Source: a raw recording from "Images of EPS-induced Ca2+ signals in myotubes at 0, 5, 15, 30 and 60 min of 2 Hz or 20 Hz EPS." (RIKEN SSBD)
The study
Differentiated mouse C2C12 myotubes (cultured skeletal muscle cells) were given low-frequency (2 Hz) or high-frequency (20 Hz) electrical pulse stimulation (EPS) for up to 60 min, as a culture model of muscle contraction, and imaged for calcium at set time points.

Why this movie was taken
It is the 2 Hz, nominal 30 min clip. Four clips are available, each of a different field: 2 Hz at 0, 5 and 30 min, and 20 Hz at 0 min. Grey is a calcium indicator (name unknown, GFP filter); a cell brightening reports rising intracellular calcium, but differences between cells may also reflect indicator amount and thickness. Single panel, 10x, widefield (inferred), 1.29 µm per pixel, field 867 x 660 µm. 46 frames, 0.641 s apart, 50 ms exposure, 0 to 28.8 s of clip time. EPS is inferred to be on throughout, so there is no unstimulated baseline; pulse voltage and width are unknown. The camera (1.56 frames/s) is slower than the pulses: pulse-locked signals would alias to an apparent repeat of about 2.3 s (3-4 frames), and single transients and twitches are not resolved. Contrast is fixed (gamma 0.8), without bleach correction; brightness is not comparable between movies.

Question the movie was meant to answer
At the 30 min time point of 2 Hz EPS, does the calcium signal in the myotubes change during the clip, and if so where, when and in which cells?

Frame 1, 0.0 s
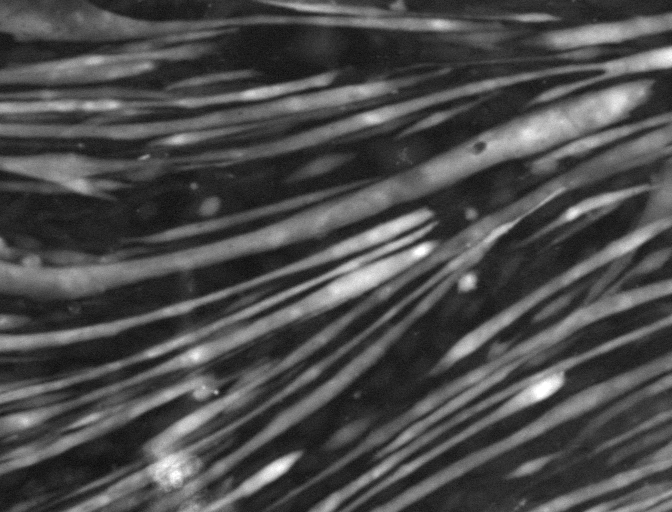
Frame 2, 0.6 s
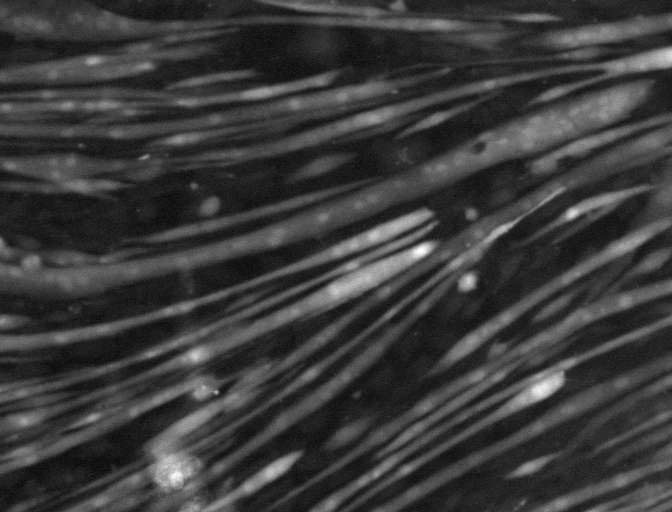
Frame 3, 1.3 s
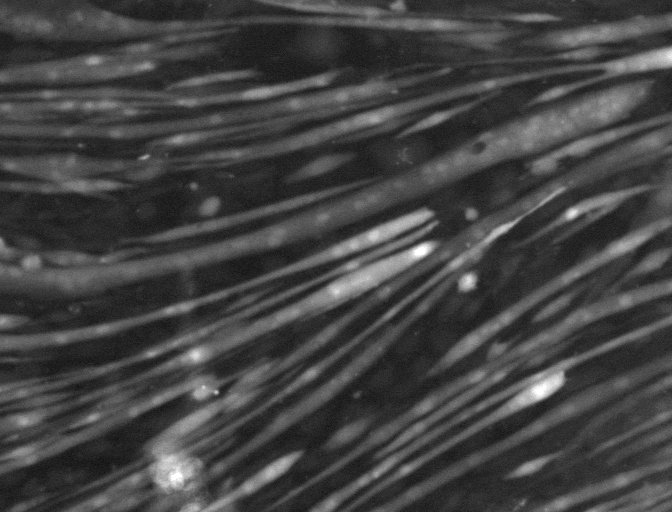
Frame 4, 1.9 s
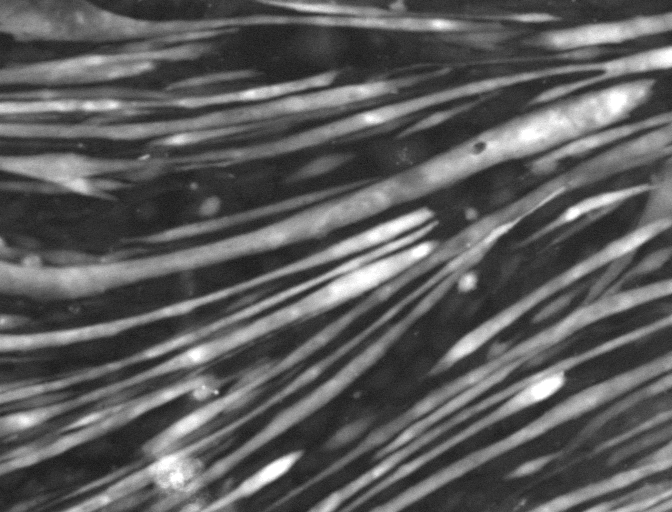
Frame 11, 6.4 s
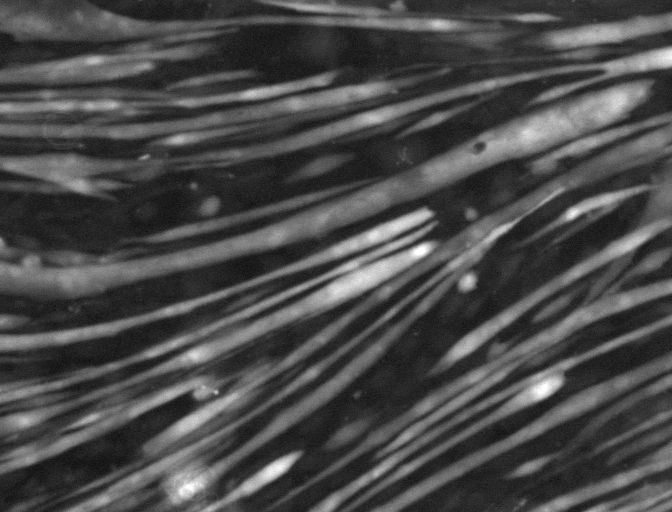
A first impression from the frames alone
One narrow myotube may release earlier and clear calcium faster than its neighbours, though all share the same repeat. Seen: in the kymograph this tube is strong at 3.8, 10.2, 16.6 and 23.0 s but weak at 6.4, 12.8 and 25.6 s. The tubes above it still show a clear response at 6.4 s and are comparatively modest at 3.8 and 16.6 s. Folding on the measured repeat of about 2.13 s places the first group just after release and the second group later on the decay. Established: myotubes in one culture differ in maturity, and therefore in T-tubules, SERCA and calcium buffering. Inference: 'together' may hide differences in latency and decay of tens of milliseconds between cells, which the slow sampling can reveal. The notes treat the field as one shared waveform. The drifting granular body adds light here in the first several seconds, so the later cycles carry the argument.

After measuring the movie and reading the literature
One muscle tube clears calcium faster than neighbours
During 2 Hz stimulation the narrow muscle tube picked out by the first reader loses its calcium signal about twice as fast as two neighbours on every cycle, while an earlier start is not shown for it; other tubes in the field also differ from each other, some in decay and some in timing.

A pulse makes a muscle cell release calcium, which is then pumped back. The first reader proposed that one narrow tube releases earlier and clears faster than its neighbours. Untested first: the cause cannot be tested here, since there is no pump or maturity marker and no ratiometric dye. Earlier release was tested and is not shown. Faster decay is shown.

The camera samples the pulses at a drifting phase: a repeat of 0.3014 cycles per frame means a 492.5 ms pulse period. Folding therefore rebuilds the transient, assuming it is the same each cycle. The tube's rise-minus-fall contrast is 0.46, against 0.22 and 0.15 in the two tubes above, and the ranking repeats across frame pairs (Spearman 0.71-0.88). It is 4th of 62 tubes, so one of several. The lead survives leaving out the frames lit by the granular body and leaving out background subtraction. It covers 8 of 12 bins along the segment; the other 4 probably contain an overlapping tube.

In the clean part of the tube the time constant is 85 ms (95% 85-97), against 240 (185-273) and 185 (143-240) in the two neighbours. Onsets are 388, 388 and 396 ms with overlapping intervals. Decay explains this tube better than delay, though a small extra delay is allowed.

The field does not follow one rule. Of 43 tubes, 26 depart from the common waveform by decay and 28 by delay, against 0 in a simulated common waveform; 14 need delay on top of decay and 12 the reverse, against 0 in simulations with only one kind of difference. My earlier claim of shared onset with varying decay is withdrawn. At 5 min delay alone fits better than decay alone, both together best; at 0 min no per-tube model is justified. What does repeat, in 2 of 2 other 2 Hz movies, is a tube-specific phase, weakly at 0 min; the 20 Hz movie gives none that reproduces in time.

Nuclei do not make it: without bright pixels the time-constant order is kept (r=0.94). Indicator effects might: brighter tubes decay slower (r=0.44). Widefield overlap does affect the left part, and slight focus movement is not excluded. Gamma did not matter.

The nearest paper opened, PMC4545874, reports similar release but different decay in fibres and myotubes, with SERCA as the proposed reason; SERCA1b silencing slows decline in C2C12, while culture age did not change decay in human myotubes. Left as new is the repeatable difference between neighbours in one C2C12 field. The source paper was not found.

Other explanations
(1) Granular body light: excluded as main cause, phase stays in frames 17-46 and at x above 230; 3%. (2) Background over-subtraction: raw trace is even earlier, ring pulse amplitude 1-2 versus 10-24; 2%. (3) Noise or a frame-wise display error: 0 of 43 tubes depart in the common-waveform simulation with the same residuals; 2%. The tube was chosen for looking unusual, but is only 4th of 62. (4) Indicator load, dye saturation or resting calcium: brighter tubes decay slower (r=0.44, p=0.003) and tubes with smaller relative response are later (r=-0.45). This goes against a pure removal reading; tube 87 is still the earliest of 43 after brightness adjustment (-14.0 ms, SD 8.0); at 5 min brightness is unrelated (r=0.21, p=0.23); 30% as main cause. (5) Nuclei, which are late: dropping the locally bright pixels leaves tau order (r=0.94) and onset order (r=0.96); 5%. (6) Earlier release alone: worse than decay alone for tube 87 by 12.5 in n log RSS; 8%. (7) Rolling shutter: no y trend at 30 min (r=0.11), but y trend at 5 min r=0.65, so it or a spatial pulse gradient is not excluded there. (8) Twitch motion or focus: centroid 0.16-0.20 px, not above residual; width swing 0.21 px equals residual at x=175; small out-of-plane motion not excluded; 5%.

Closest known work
Nearest: PMC4545874 (opened, passages): human muscle fibres and myotubes release calcium with similar kinetics but decay with 146 versus 888 ms, attributed to SERCA amount and organisation. Same: difference in decay with similar release. Differs: cell types, not neighbours in one C2C12 field. PMC4404259 (opened, passages): SERCA1b silencing in C2C12 slows calcium decline; a possible mechanism, but KCl stimulation and no natural spread. PMC3534077 (opened, passages): C2C12, Fluo-8, 1 Hz; Fig 4B caption says raw traces from five arbitrary points are plotted, so differences may be visible there; decay not reported in passages read. PMC8097894 (opened, passages): decay time did not differ between 4 and 10 days in human myotubes, against simple maturity; dots are field means. PMC5593883 (opened, passages): similar kinetics at different places within one C2C12 myotube. PMC4561302 (opened, passages): nothing on tube-to-tube decay in passages found. Left as new: a repeatable decay difference between neighbouring C2C12 tubes in a single paced field.

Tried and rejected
My first reading, that all tubes share onset and differ only in decay, was withdrawn: it was best by a small margin at 30 min (BIC -6232 decay, -6209 delay, -6220 both; -6298, -6265, -6267), ended level when nuclei were left out (-6379, -6378, -6380), lost in one half-tube fit, and lost at 5 min. Per tube, decay was better than delay in 11 of 43 and delay better in 13 of 43. Whole-segment fit of 87 mixed two waveforms and was replaced by x>=150. Half-rise times jump between 381 and 403 ms and were not used. First phase map had an arbitrary zero. Background alone gave no valid lock. Position x: r=0.19 at 30 min, 0.47 at 5 min. Searches for within-culture decay differences and equivalent-time sampling found no match in titles and openings. Not possible here: triggered fast imaging, ratiometric dye, SERCA staining.

